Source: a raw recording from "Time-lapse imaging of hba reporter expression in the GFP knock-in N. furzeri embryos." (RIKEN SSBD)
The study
African turquoise killifish (Nothobranchius furzeri) embryos were injected at the one-cell stage with Cas9 mRNA, two guide RNAs and a donor plasmid. This was designed to insert an hsp70 basal promoter-GFP cassette into the 5' UTR region of hba (embryonic alpha hemoglobin, an erythrocyte marker), so that hba regulatory sequences drive GFP.

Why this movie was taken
To record the reporter in one living injected (F0) embryo inside its egg; labelling may be mosaic (inferred). Age is probably 8 days post-fertilization and the microscope an Olympus FV3000 confocal (both inferred). Left: bright-field in grey with GFP in green. Right: the same field, GFP alone. Each panel is 512 x 512 pixels, about 2.47 µm per pixel. There are 100 consecutive frames. The archive lists 0.14 s per frame, but this may be only the export playback rate, so speeds and rates cannot be derived and fast motion may be undersampled. GFP was lightly smoothed and brightened, saturating the brightest spots; contrast is fixed, with no registration or time binning. No stimulus or drug is recorded; temperature and embryo orientation are unknown.

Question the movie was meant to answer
Where does hba reporter GFP appear in the living embryo, and what does the signal do over the recording?

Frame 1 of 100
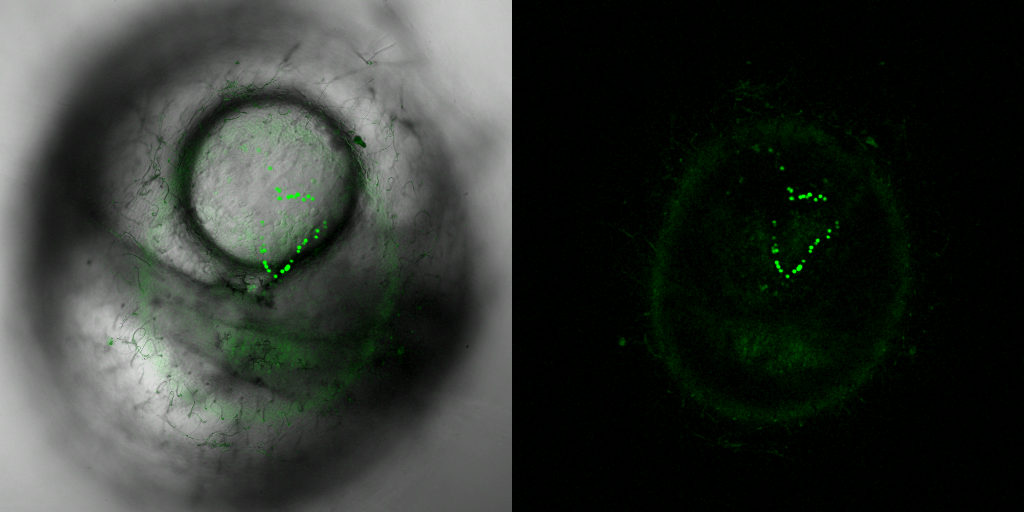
The system is a living killifish embryo inside its egg, at a stage when blood is probably already circulating over the yolk. In fish, primitive erythrocytes fill with embryonic hemoglobin, leave the body through vessels spread over the yolk, where they can exchange gas, and return to the heart. Here Cas9-directed insertion is meant to put GFP under hba control, so a cell that switches on the globin programme should also make GFP and become traceable. The chorion carries its hair-like filaments, the large clear sphere is most likely the yolk's oil droplet, and branched melanophores mark pigmented tissue, probably on or near the embryo's body.

The reporter is already on in a few dozen discrete, rounded cells roughly 8–10 µm across, about right for erythrocytes. They line up in single file as a short row over the droplet and a V-shaped path at its edge, which suggests narrow vessels rather than scattered yolk cells. Gaps between them could hold unlabelled erythrocytes, as expected if the F0 embryo is mosaic. The faint ring and the haze by the melanophores look more like autofluorescence or out-of-focus signal than hba expression. One frame cannot show flow; displacement of these cells along fixed paths would test it.

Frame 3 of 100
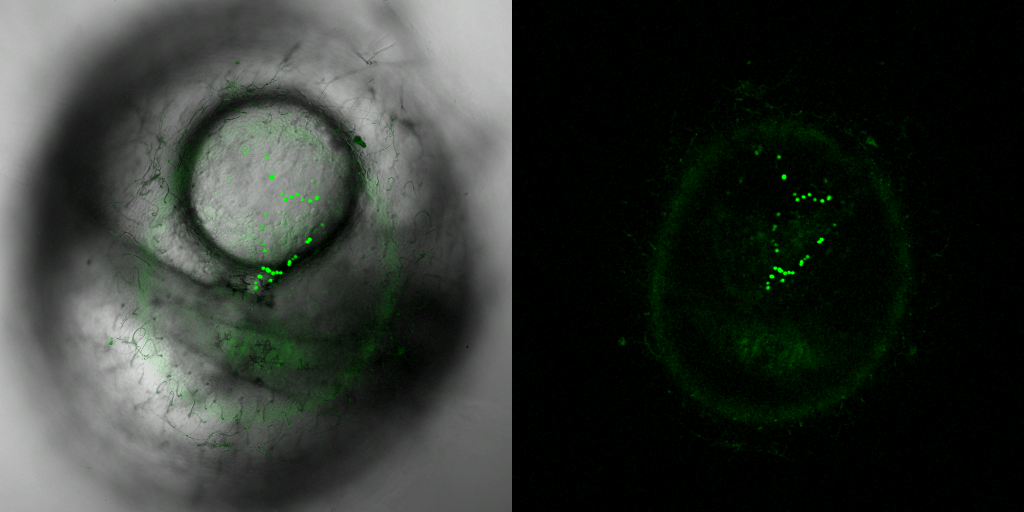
The reporter-positive cells are moving through the embryo's vessels, which is the test the first note asked for. They change places in every frame but keep to the same narrow paths, so they behave as circulating blood cells and are very probably erythrocytes. The row over the droplet thins to a few cells and then refills, as uneven trains of labelled cells pass.

The V now looks more like a Y. One cell and then several lie beyond its tip, beside the pigmented patch, revealing a third limb. The tip is therefore a junction, but these frames do not show whether the third limb feeds the two arms or drains them. Cells in the short arm match best between the first two frames if they move away from the junction, yet the next pair of frames does not repeat this, and similar cells are easily mismatched. The new positions reflect transport rather than hba switching on locally, since GFP would need far longer to accumulate. The ring and the haze stay put, consistent with background rather than flowing blood.

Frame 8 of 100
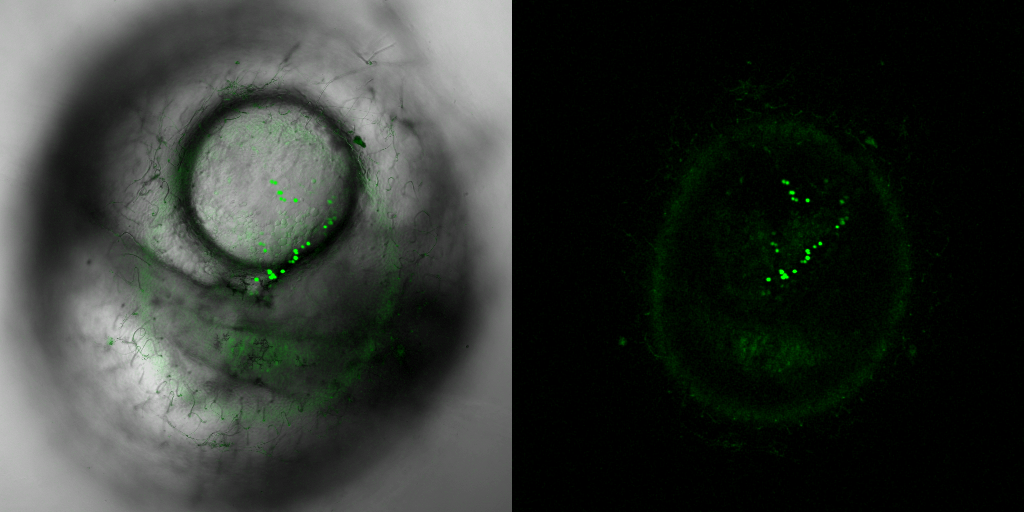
The labelled erythrocytes now trace what looks like one winding vessel, linking the row over the droplet to the long arm of the Y, which the earlier notes treated as separate. Cells occupy a descending stretch, the row and a bend at the droplet's edge, where they look dimmer and probably lie out of focus, and then the long arm as far as the junction. The link is anatomical: cells in the row and long arm change too much between frames to show which way each is moving.

The short arm gives the first usable direction. Its cells match best from frame to frame if they travel away from the junction and up toward the start of the row, by very roughly 50–70 µm each time. The junction would then supply this arm, and the limb beside the pigmented patch would probably bring blood in rather than carry it out. Labelled cells arrive unevenly in every segment; mosaic labelling of a steady stream could produce such gaps, as could uneven or heartbeat-driven flow. In the last frame the tissue below the melanophores also shifts slightly, while the droplet stays still.

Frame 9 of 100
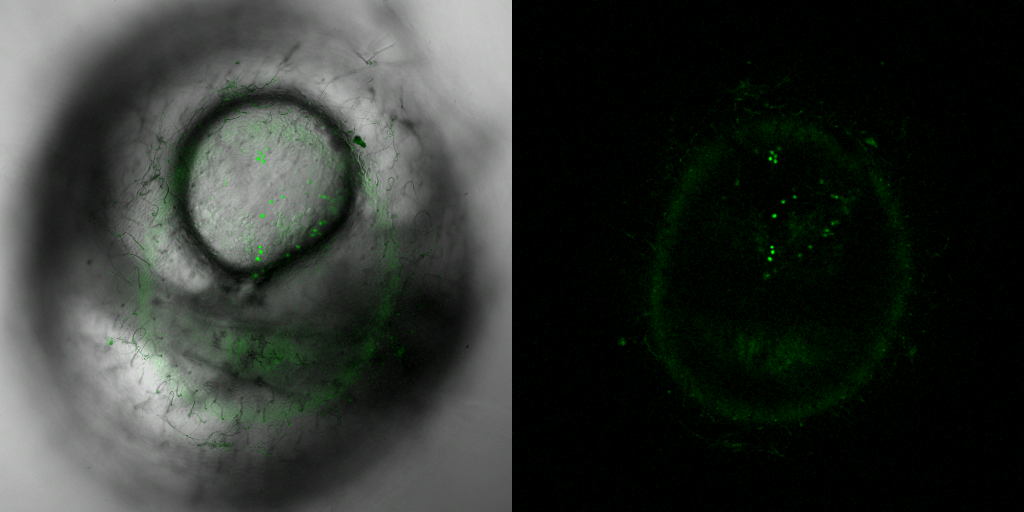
The yolk region deforms while blood keeps moving through it. The droplet's rim flattens along the side carrying the long arm and draws to a blunt point at the pigmented junction. The long-arm vessel is displaced inward with it by roughly one or two cell diameters. The chorionic filaments and faint ring stay put, so this is tissue movement rather than a shifted egg. It follows the slight stir below the melanophores in the previous frame, so the pull may have started in the embryo's body. A body twitch, a yolk-sac contraction or a tug from a nearby heart are all possible, and recurrence would help separate them.

Erythrocytes in the long arm are now fewer and dimmer. Some have probably moved on and others tilted out of focus, so the dimming need not mean less GFP. A fresh cluster sits high on the descending stretch, while three spaced cells curve between the upper short arm and the row. Their places fit cells that were lower in the short arm one frame ago and have moved on toward the row, though the deformation makes that match provisional.

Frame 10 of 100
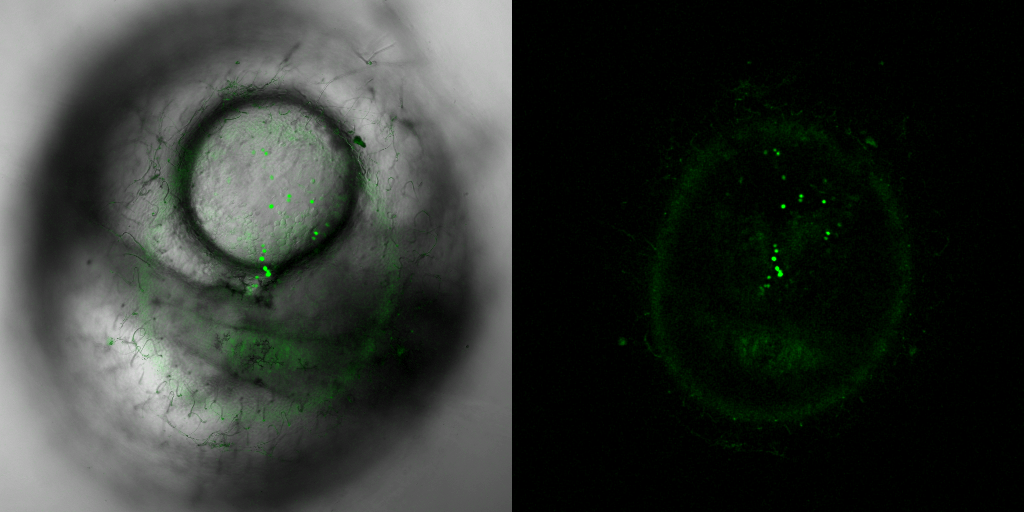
The yolk region springs back almost completely within one frame. The droplet regains the outline it had before the movement, with its side along the long arm naturally a little flat, and only the rim on the short-arm side remains displaced, by about 4 µm. The pigmented patch at the junction returns to its place and comes back into focus. A single brief pull with fast recovery fits a body twitch or yolk-sac contraction better than a beating heart, though one event cannot decide.

Blood keeps moving: labelled erythrocytes form a short file in the short arm next to the junction, and several blurred ones lie in the limb beyond it. The lower long arm has lost its cells, leaving a few higher up. The junction cells look brighter probably because they have come into focus, not because hba expression rose. One bright cell lies just below the start of the row, on the path that links it to the short arm, so that link carries labelled cells, although most of it is empty now.

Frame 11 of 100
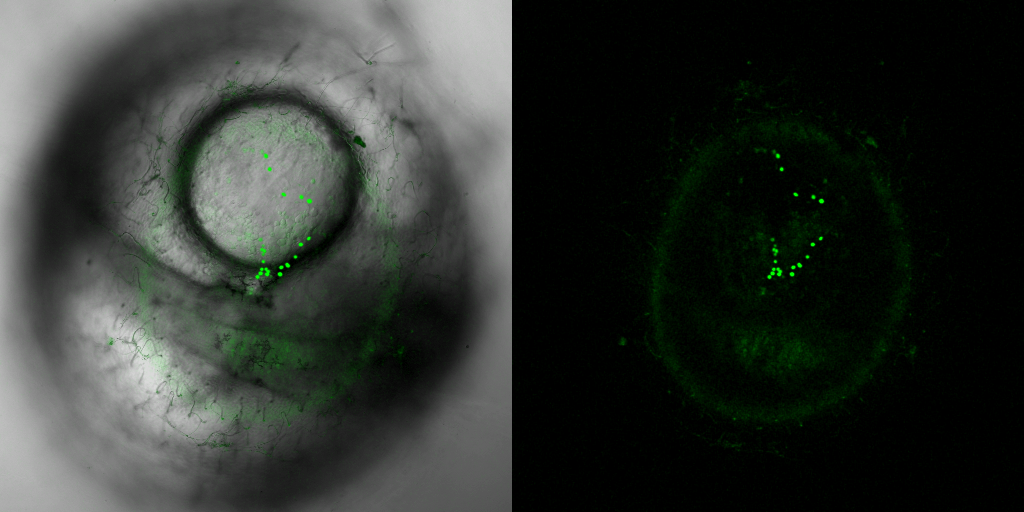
The long arm has refilled with labelled erythrocytes. Where the previous frame had three cells high on that arm, spaced cells now occupy it almost to the junction. The filling does not reveal a direction: the new cells may have come from the junction or from the bend, or may have been there but out of focus, because cells in this arm can be replaced between two frames.

The short arm still carries a file, and seven or eight erythrocytes now crowd the junction, while the limb beyond is almost empty except for one dim spot. If that limb supplies the arms, a batch has just arrived through it and is about to enter them; a chance bunching of cells would look the same.

The droplet has settled into its resting outline, with its side along the long arm only gently flattened as it was before the movement. The embryo's twitch or contraction was therefore brief and left the vessels in place. The cell that lay on the link below the row is gone, and the row now holds three cells.

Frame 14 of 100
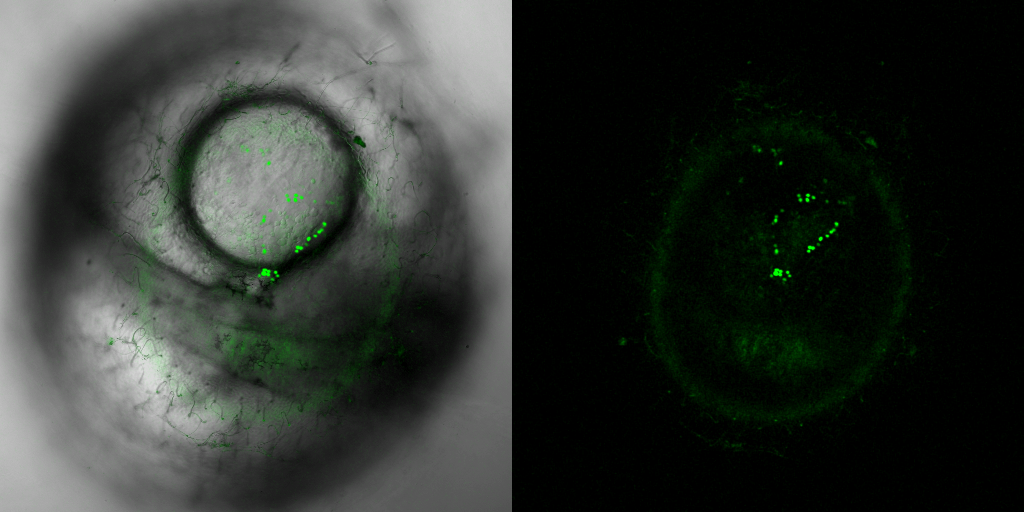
The short arm is sending erythrocytes from the junction up to the row. Labelled cells first reach farther up this arm and then form a loose chain whose top lies close to the start of the row, as expected for cells that keep advancing in that direction. The start of the row is therefore probably a meeting point, where blood from the short arm joins blood from the descending stretch, although no single cell can be followed through it.

On the long arm, the file first reaches farther back toward the bend. Now its lower end is empty, while a compact train of about nine cells occupies the upper part. That order could mean that a batch has left the junction and is moving away along the arm, but the cells are too alike to be sure.

The junction stays crowded throughout, with cells side by side, so the vessel probably widens there. Only an occasional cell or dim spot appears beyond it. Erythrocytes may gather where the limb opens into the two arms before being carried onward, or may enter from vessels that lie out of focus.

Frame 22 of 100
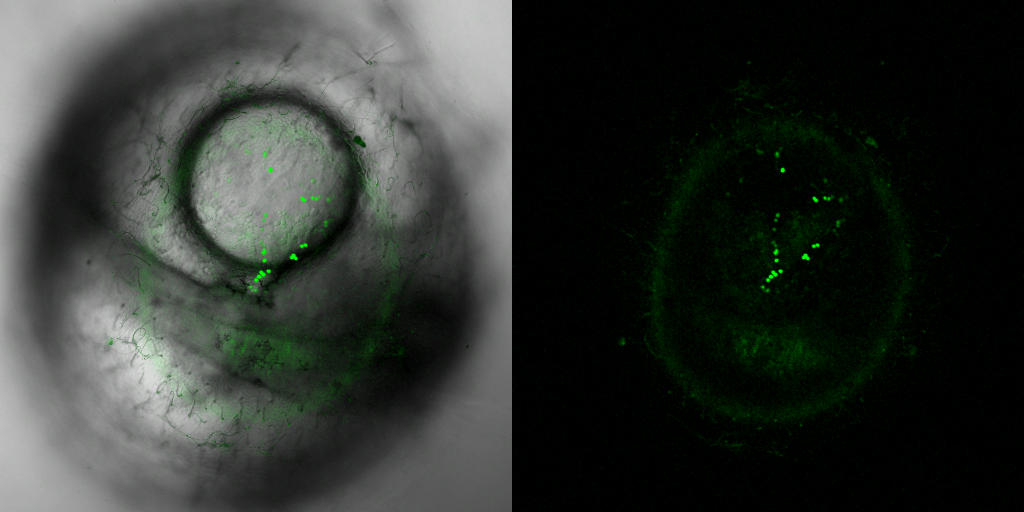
The junction is passing erythrocytes onward, not just collecting them. Its earlier crowd first loosens to two or three labelled cells while a file occupies the lower long arm. It then packs again, and finally a short diagonal file occupies the limb beside the pigmented patch. The crowd therefore comes and goes. In the short arm the cells keep advancing from the junction toward the row, so this limb, which now carries labelled cells repeatedly, is probably the route by which they enter. The long arm is harder to read because its cells travel much farther between frames, but its pattern also begins to favour movement away from the junction. Pumped, intermittent supply would explain the packing and loosening, but so would uneven arrivals, or tissue motion tilting the limb into focus.

Upstream of the row, the descending stretch briefly carries a chain into it, and a few cells lie between the row and the short arm. The two streams therefore probably meet near the start of the row. The long arm fills and thins again without a clear rhythm. Redistribution of already labelled cells explains these changes, with no sign of new hba activation.

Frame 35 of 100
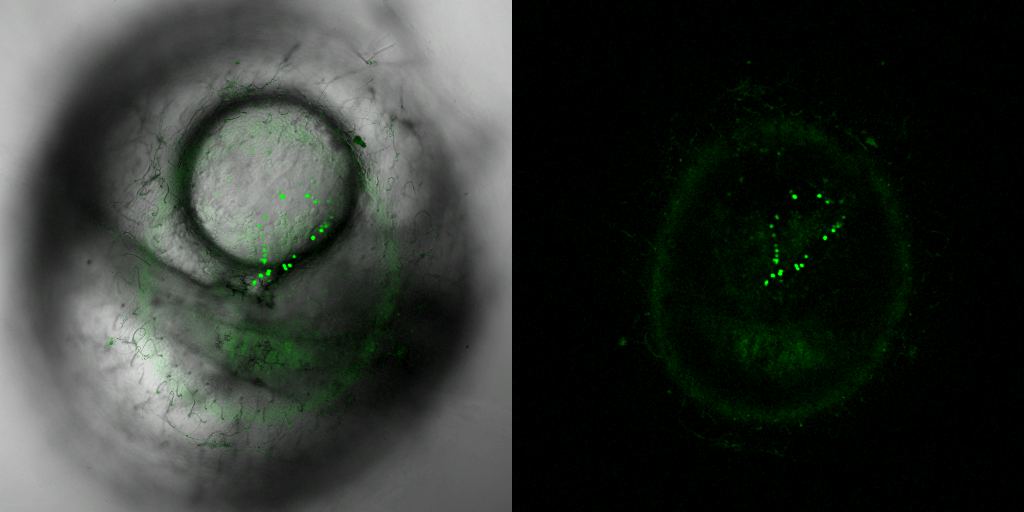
The erythrocytes' route is now much clearer, and blood runs from the junction outward. Cells leave the junction along both arms. Those in the short arm climb to the start of the row, where they meet cells coming down the descending stretch, and the combined stream continues along the row. Those in the long arm run from the junction toward the bend. The row and long arm therefore converge at the droplet's edge, where both fade, probably into a collecting vessel that dips out of focus. Between frames, short-arm cells advance about 50–70 µm near the junction and over 100 µm near the row, while long-arm cells advance roughly 150–190 µm, so long-arm batches are replaced almost every frame.

Midway through the interval a nearly continuous chain occupies the short arm, the descending stretch and the row together. Cells then bunch at the meeting point, and by now the descending stretch is nearly empty.

The junction alternates between crowded and looser. The limb beside the pigment briefly carries five or six cells, and dim cells appear in a second, parallel limb whose cells tend to be followed by cells in the long arm. Both limbs are probably inflow. The droplet's rim shows no comparable strong flattening here, so tissue contraction is not needed to explain these pulses; patchy labelling of steady flow remains plausible.

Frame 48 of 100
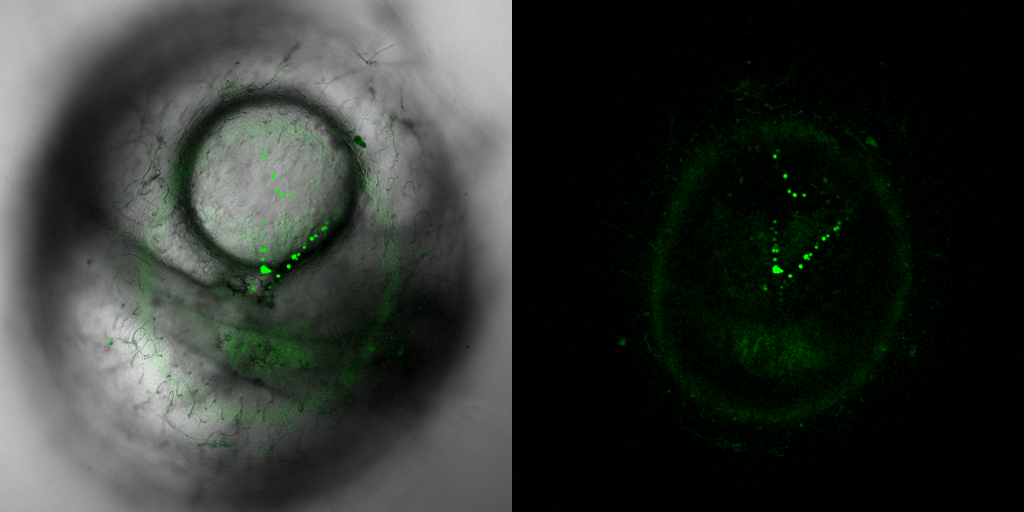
The junction keeps loading erythrocytes into both arms, and the long arm carries the faster stream. It alternates between dense trains and gaps: two frames ago it was almost bare above a crowded junction, one frame later a dense file filled it, and it now still carries about a dozen labelled cells. Emptying of the crowd into the arm would explain this, although new cells must also have entered, because the junction is already packed again. The short arm usually keeps four to six cells, thinning only briefly. Its cells move a shorter distance between frames, so slower flow, not only uneven sorting of labelled cells, sets the two arms apart.

The descending stretch refills early and then feeds repeated short files into the row. The stretch between the short arm and the row shows chains of three or four cells at times and only single cells at others, as batches from the short arm reach the meeting point.

At the junction, cells disperse, then pack into a bright, partly merged clump while the limbs beside the pigment carry only dim spots. Inflow in bursts would give this pattern, though cells entering out of focus could too. The vessel paths barely shift, so these fluctuations need no large tissue contraction.

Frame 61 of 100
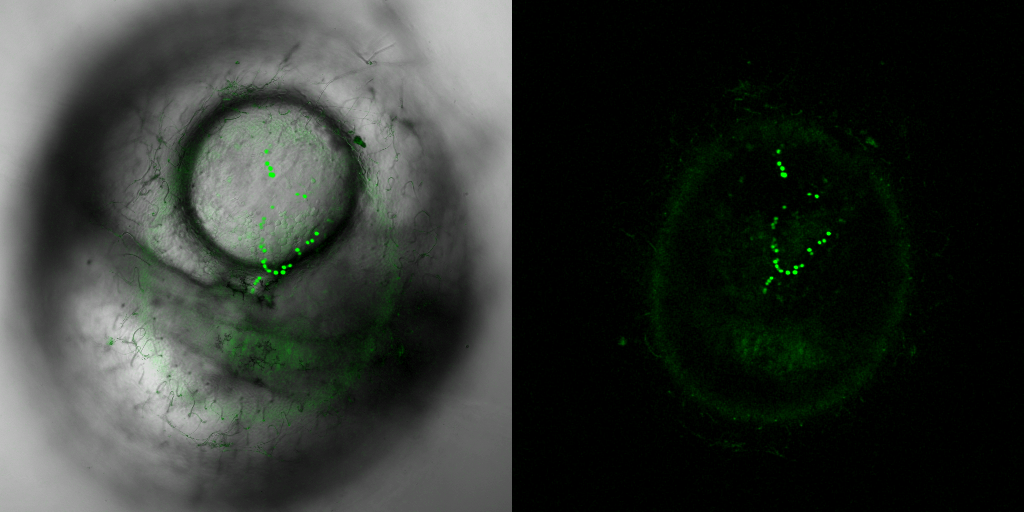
The vessel junction releases its erythrocytes into the two arms. The packed clump loosens within about two frames as cells move up the short arm and on toward the row, while a fresh diagonal file of five or six labelled cells comes in through the limb beside the pigment, without visible deformation of the droplet's rim. The junction is crowded again in the next frame, as expected if that file has reached it. The limb then thins to one or a few cells, some dim, and by now holds another short file. This strengthens the case for inflow in pulses. The heart could drive them, but batches of labelled cells in steady flow could too, and no regular rhythm is clear.

Above, the link from the short arm to the row fills repeatedly with short chains of labelled cells, each fitting a batch that was lower in the short arm a frame or two earlier. Elsewhere, erythrocytes bunch along the row and dim cells lie round the bend while the long arm is sparse; that arm then refills. A fresh group now occupies the descending stretch, again fitting recirculation or continued supply rather than new hba activation.

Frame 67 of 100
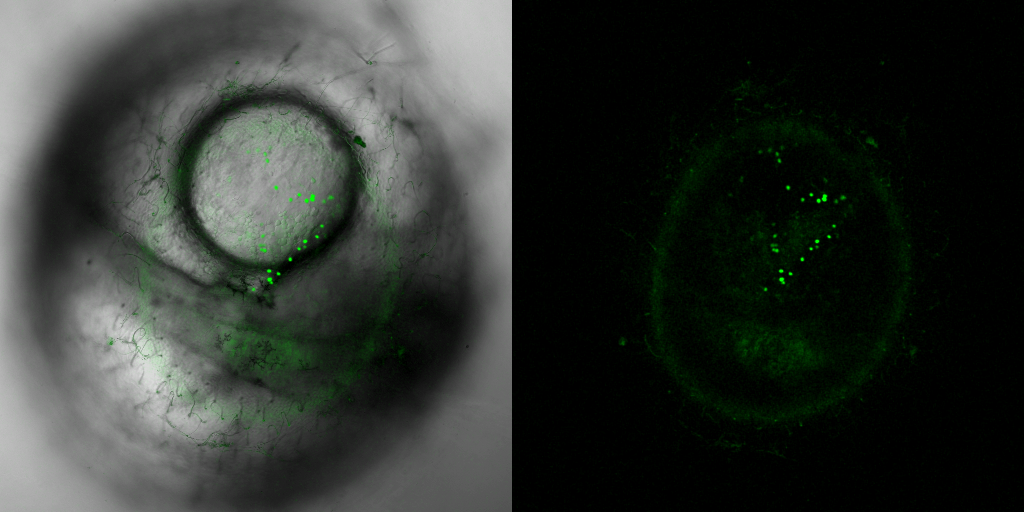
Two streams of erythrocytes meet at the start of the row in quick succession. A chain of about four labelled cells in the descending stretch gives way to a similar group at the start of the row. At the same time a file of about nine cells fills the short arm; one frame later its upper part has become a continuous arc through the meeting point, and in the next frame the row is full. This is the clearest support yet for blood climbing the short arm and joining the row, although cell identities are still inferred. Dim cells also appear intermittently beside the top of the descending stretch, hinting at feeder vessels that curve out of focus over the droplet.

On the long arm, labelled trains appear midway, then over most of its length, then near the junction. Cells here run from the junction toward the bend and cross most of the arm between frames, so these are probably successive batches rather than one train shifting back. By now the junction holds only about four cells, the long arm is sparse and the limb beside the pigment shows one. Fresh cells already occupy the row. The droplet's rim stays steady, so this redistribution needs no large contraction.

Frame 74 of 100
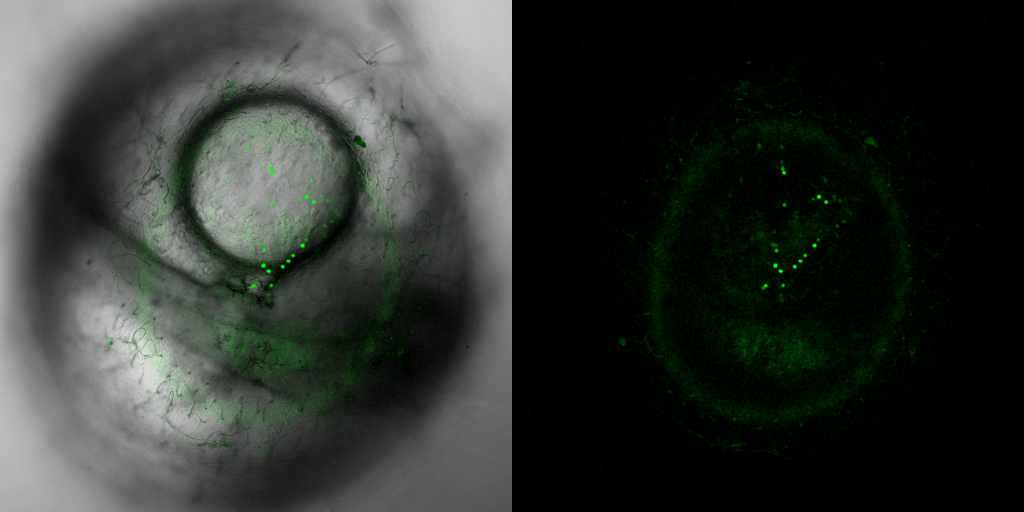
The erythrocytes now mark nearly the whole visible route. Late in the interval, labelled cells occupy the dim feeders at the top of the droplet, the descending stretch, the short arm, their meeting point and the row. The feeders reach the descending stretch from both sides, so it probably collects blood from more than one vessel that curves into focus.

At the other end, the junction packs with cells reaching back into the limb beside the pigment, loosens as a train fills the long arm, then thins again. By now most segments hold fewer labelled cells, consistent with a gap between batches rather than reduced hba expression.

Beyond the junction, labelled cells now lie in two places: a bright pair along the usual diagonal path and one clear cell with dimmer ones to its side, where faint ones also appeared briefly before. Two inflow limbs therefore seem to reach the junction from the pigmented tissue, the diagonal one leading mainly into the short arm and the other into the long arm. The droplet's rim stays steady, but in the last frame the tissue at the yolk's edge on the short-arm side shifts faintly, far less than in the early contraction.

